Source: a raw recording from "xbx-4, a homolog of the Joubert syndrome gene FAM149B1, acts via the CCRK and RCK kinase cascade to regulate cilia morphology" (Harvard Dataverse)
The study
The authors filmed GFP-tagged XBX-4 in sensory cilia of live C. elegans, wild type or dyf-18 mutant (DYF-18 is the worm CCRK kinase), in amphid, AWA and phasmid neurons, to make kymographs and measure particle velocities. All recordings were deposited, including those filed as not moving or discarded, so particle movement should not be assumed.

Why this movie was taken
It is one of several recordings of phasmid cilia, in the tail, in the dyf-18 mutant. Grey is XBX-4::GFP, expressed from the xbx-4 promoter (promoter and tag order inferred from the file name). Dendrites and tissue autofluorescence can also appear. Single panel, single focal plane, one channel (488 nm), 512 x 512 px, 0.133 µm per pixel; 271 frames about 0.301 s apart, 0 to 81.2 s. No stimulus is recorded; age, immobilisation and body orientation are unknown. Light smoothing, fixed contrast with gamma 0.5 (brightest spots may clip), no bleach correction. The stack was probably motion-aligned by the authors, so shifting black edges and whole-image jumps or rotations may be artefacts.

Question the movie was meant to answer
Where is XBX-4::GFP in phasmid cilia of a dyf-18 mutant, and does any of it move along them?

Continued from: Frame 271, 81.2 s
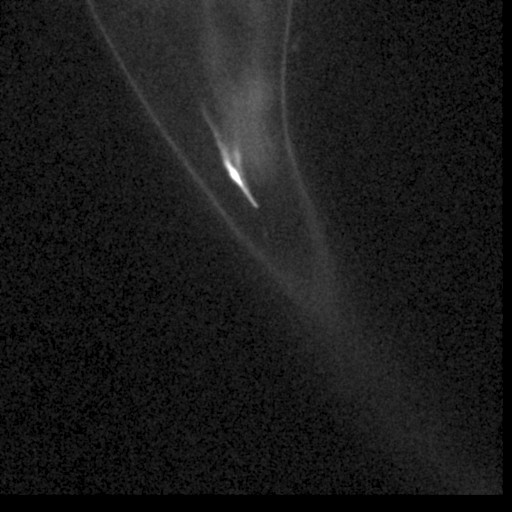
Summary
PHA and PHB are phasmid chemosensory neurons that send dendrites to sensory cilia in a glial channel of the tail. IFT normally carries cargo along the axoneme: kinesin-2 drives trains tipward and dynein returns them, at about 0.8–1.3 µm/s in amphid and phasmid cilia (PMC3112216). DYF-18 belongs to a kinase pathway that, in other work, restricts cilium length, partly by modulating IFT (PMC9391949).

In this dyf-18 mutant, XBX-4::GFP already filled the cilium at 0.0 s. It was concentrated in a swelling, probably at or near the ciliary base, and continued about 5–6 µm to a sharp distal boundary that held to about 0.1 µm until 81.2 s. Brightness shifted between compartments three times, each with a small movement of the tail: at 1.8 s, from 44.2 s and at 73.1 s. Each time the dendrite and a second prong brightened and the distal shaft dimmed, so changed tilt is likelier than redistribution. The shaft's middle also brightened by roughly 15% between about 5 and 15 s, and the distal third dimmed from about 31 s, both in place. A mostly retained or slowly exchanging pool is the simplest explanation.

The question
The movie answers where XBX-4 is: in the cilium, richest near the base, with weaker signal in the dendrite and a very faint spot about 3 µm beyond the rod.

It also gives a bounded answer on movement. Followed at every 0.3 s step from about 2 to 81 s, no particle crosses the thin shaft in either direction. Particles with about 15–20% of the shaft's brightness, crossing at 0.3–1 µm/s, would almost all have been noticed. Dimmer, shorter or closely spaced runs, and any movement within the clipped basal pool, would not. XBX-4 can move in this tissue: the same search finds tipward tracks at about 0.3–0.4 µm/s in another dyf-18 phasmid recording and roughly 0.5–0.7 µm/s in a wild-type one. The stillness is therefore a property of this cilium or this recording, not proof of a dyf-18 effect. Comparing genotypes needs many cilia.

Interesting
1. XBX-4 stops abruptly, yet a double spot and a separate curved thread about 4 µm long persist beyond the rod in averaged frames. XBX-4 may be enriched in the middle segment, as another Joubert syndrome protein, CEP41, is in phasmid cilia (PMC8185565), with the thread as a dim distal stretch. But in a wild-type recording a similar thread runs from the ciliary tip to the body surface, so it could be the channel lining, and the rod's end could be the true tip. Confidence is low. Co-imaging an axonemal or membrane marker, with an unlabelled control for autofluorescence, would test it.

2. The second prong joins the dendrite near the brightest swelling, and in the wild-type recording two processes likewise converge on each side. The swelling may therefore combine PHA and PHB cilia or bases, rather than one basal pool. Confidence is fairly high for two converging processes and low for what makes the swelling. Single-neuron labelling with a transition-zone marker would separate these.

3. Two dyf-18 recordings differ: XBX-4 runs tipward in one and is untraceable here. This cilium may carry few loaded trains, or a large resident pool may mask them. Confidence that it differs from the other recording is moderate, and low for the cause. FRAP of the distal shaft would measure exchange, and two-colour imaging with an IFT protein would show whether trains run without detectable XBX-4.

